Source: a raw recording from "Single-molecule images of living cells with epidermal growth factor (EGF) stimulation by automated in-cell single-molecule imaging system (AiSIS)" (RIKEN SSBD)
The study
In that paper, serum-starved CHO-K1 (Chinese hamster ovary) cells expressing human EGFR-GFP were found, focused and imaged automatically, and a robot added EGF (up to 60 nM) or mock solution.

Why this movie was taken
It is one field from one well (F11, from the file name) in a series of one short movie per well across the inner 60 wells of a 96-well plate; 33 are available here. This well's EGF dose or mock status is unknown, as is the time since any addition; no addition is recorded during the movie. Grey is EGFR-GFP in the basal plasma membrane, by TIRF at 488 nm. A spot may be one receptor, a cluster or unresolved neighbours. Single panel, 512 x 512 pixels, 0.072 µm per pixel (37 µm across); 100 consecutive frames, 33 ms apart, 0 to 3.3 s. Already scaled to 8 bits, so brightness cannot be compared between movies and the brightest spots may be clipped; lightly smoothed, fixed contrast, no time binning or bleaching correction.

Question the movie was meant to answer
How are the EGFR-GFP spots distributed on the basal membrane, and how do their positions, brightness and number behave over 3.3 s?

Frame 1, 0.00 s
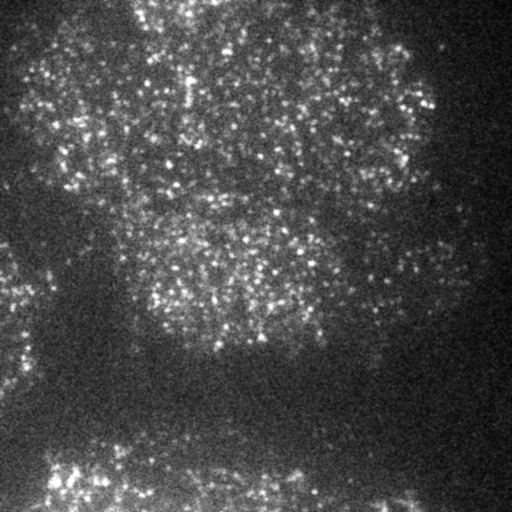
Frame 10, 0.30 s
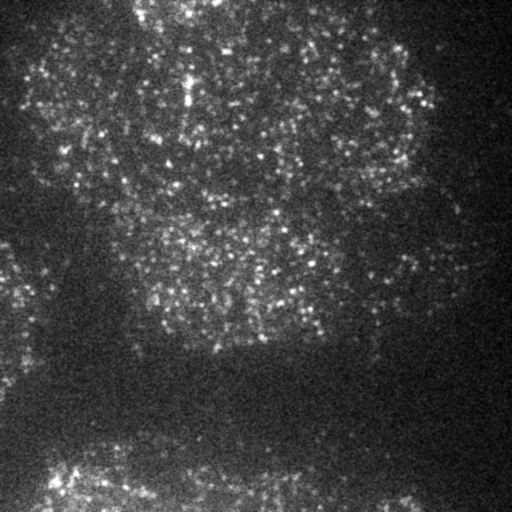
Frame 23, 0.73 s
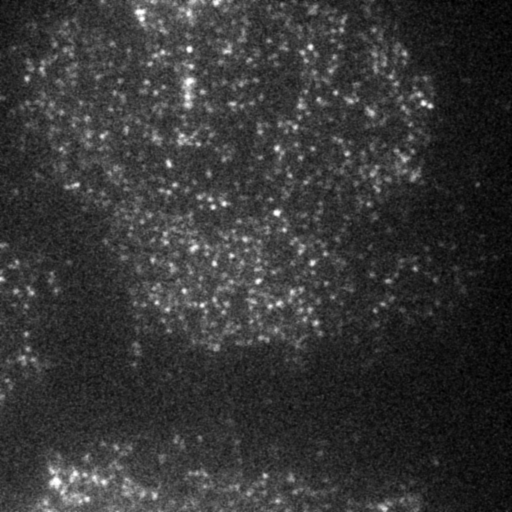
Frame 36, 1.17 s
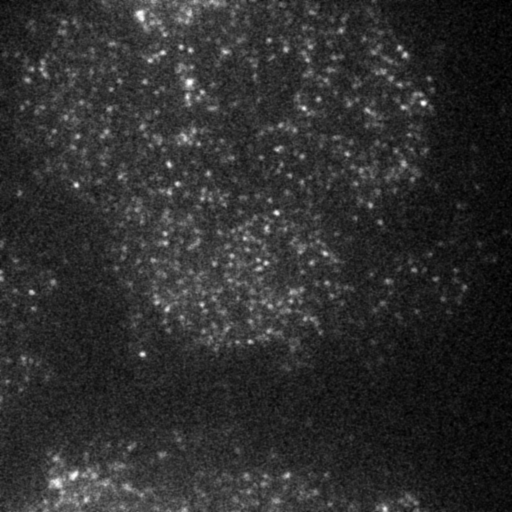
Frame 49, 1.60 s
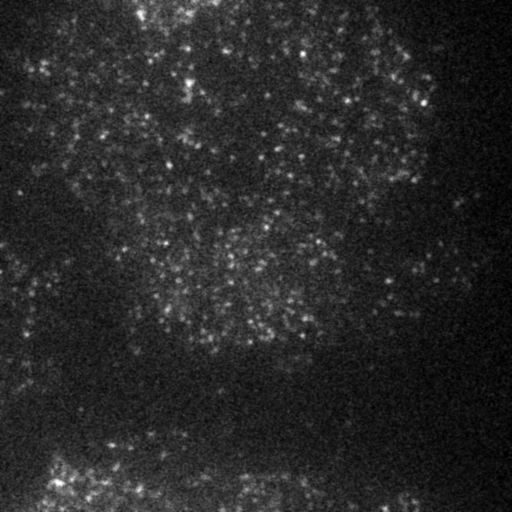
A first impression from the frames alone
One straight line in the membrane holds EGFR throughout, and a receptor patch lies on its extension. Seen: EGFR-GFP occupies a thin straight streak at 0.00 s. It shrinks to two aligned spots by 3.30 s but never leaves the line. Until about 1.6 s an irregular receptor patch lies on its extension toward the lower lobe. At about 0.63-0.83 s isolated spots on both sides of the streak make the aligned structure look several micrometres long. Inference: a persistent linear structure (membrane fold, adhesion or actin bundle, or a cell-cell seam) sets where receptors stop. Alternatives: chance alignment of the spots beyond the streak, or extra membrane area in a fold that only looks like enrichment.

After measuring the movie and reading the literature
One short receptor streak; no longer line shown
In one cell of one movie, fluorescent EGF receptors mark a single fixed streak about 2 micrometres long that is unlikely to be a chance row of spots, but the claimed longer line through a receptor patch and any trapping or barrier are not shown.

This report rests on one streak in one cell in one movie. No membrane, actin, adhesion or clathrin marker exists here and no other well could be opened, so what the streak is, and why receptors are there, is untested.

What is seen: on the basal membrane a vertical line of EGFR-GFP, 2.3 um long and near diffraction-limited in width, is present in all four quarters of the movie. It is the strongest ridge in the field, though late in the movie only slightly above the next (0.306 vs 0.272). To test chance, I moved the cell's spots to random or jittered positions and searched the whole cell for the best ridge. Chance matched the streak in 0 of 120 runs for the first half and 1 of 120 for the second. The test assumes independent spots, so natural clustering could make chance rows somewhat commoner.

Could the images have made it? Averaging can join separate spots into a line, but the bar is visible in single frames. Each frame was smoothed slightly and early frames are partly clipped, which could widen or fuse neighbours; the line persists where few pixels are clipped. There is no drift, column offset or block pattern.

What does not hold: the flanks are not spot-free, and receptors spread off the axis, most in the third quarter (26 of 82 localisations beyond 3 pixels). The last frames show a sideways row plus one lower spot. The patch is real but 1.9 um wide, peaking either side of the axis, beyond a dimmer gap. Along the full extension, localisations match random lines (p=0.18 and 0.37). Nearer parts reach about 0.04-0.05, and lower against rotated lines, but were chosen after seeing the movie. A longer line or a barrier is not supported.

Movement along the streak looked possible, since signal spreads more along than across. The direct test went against needing it: three fixed emitters of changing brightness fit the late lower streak as well as two moving spots, with fewer parameters. Only one of five long tracks was unusually elongated.

The best reading is a short pre-existing linear structure, about 75%. A fold with simply more membrane explains all of it, and topography is a documented cause of false clustering. Fibre-like membrane patterns over actin are published, as is EGFR gathering at clathrin lattices. The source paper passages read do not mention lines. What remains new is one unidentified example.

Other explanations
(1) Extra membrane in a fold, no trapping: fits everything seen; not separable without a membrane dye; about 40%, inside the main explanation. (2) Chance row of 3-5 slow clusters: supported by dense spots (about 380-600 detections per frame), post-hoc choice, and the adequacy of three fixed emitters for the late lower part; against it, 0 of 120 and 1 of 120 null runs; about 15%. (3) Cell-cell seam: about 5%; signal continues on both sides with no boundary, though two thin cells could meet without a gap. (4) Camera or codec artefact because the line is exactly vertical: only 32 rows, no column offset outside the cell, no 8-px block pattern, features shift 1-2 px; about 3%. (5) Clipping: up to 55 near-saturated pixels early can thicken the line, not create it; the later frames, with few clipped pixels, keep it. (6) A barrier that sets where receptors stop: not supported (flanks ordinary, extension at chance).

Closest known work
Nearest opened: PMC13113970 (passages): fibre-like 'ghost' patterns of GPI- and inner-leaflet probes in TIRF, aligned with actin and abolished by latrunculin. Same: linear membrane-probe pattern. Differs: many fibres, actin shown, no EGFR single molecules. It cites a 2024 paper titled 'EGFR does not directly interact with cortical actin', which I could not find; its title argues against direct actin binding. PMC11217499 (opened, passages): membrane topography mimics clustering, so a membrane marker is needed; TfR and CD59, not EGFR. PMC8850434 (opened, passages): EGFR-GFP gathers at clathrin after EGF, with flat lattices growing; HSC3 cells, no single line. PMC10567576 (opened, passages): curved adhesions on fibres, integrin b5 at curved membrane; no EGFR in passages returned. PMC7279600 (opened, passages): HER2 in ruffles, excluded from focal adhesions, which argues by analogy against a focal adhesion. PMC4648588 (opened, passages): EGFR free, confined and immobile states, pits; no line. Left as new: only one more example, without identity.

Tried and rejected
Extension test against rotated and random lines: near arm borderline, full extension at chance, while the same test finds the streak. Column, drift and block artefacts: none. Angular spectrum: mixed, 0.75-1.26, no clear vertical or horizontal excess attributable to an artefact. Motion along the streak: track axis ratios 1.33, 14.56, 4.59, 2.46 and 1.89, only one beyond the 99th percentile; flux steadiness CV 0.17 equals controls and does not separate motion from blinking, and flux correlates with width (0.52), which weakens a conserved-molecule reading; peak position SD 2.17 px vs 0.31-0.41 includes one outlier from the upper spot; fixed-emitter fit as good as moving. Failed runs: lag autocorrelation was nan; a check returned no output and was rerun as a check.

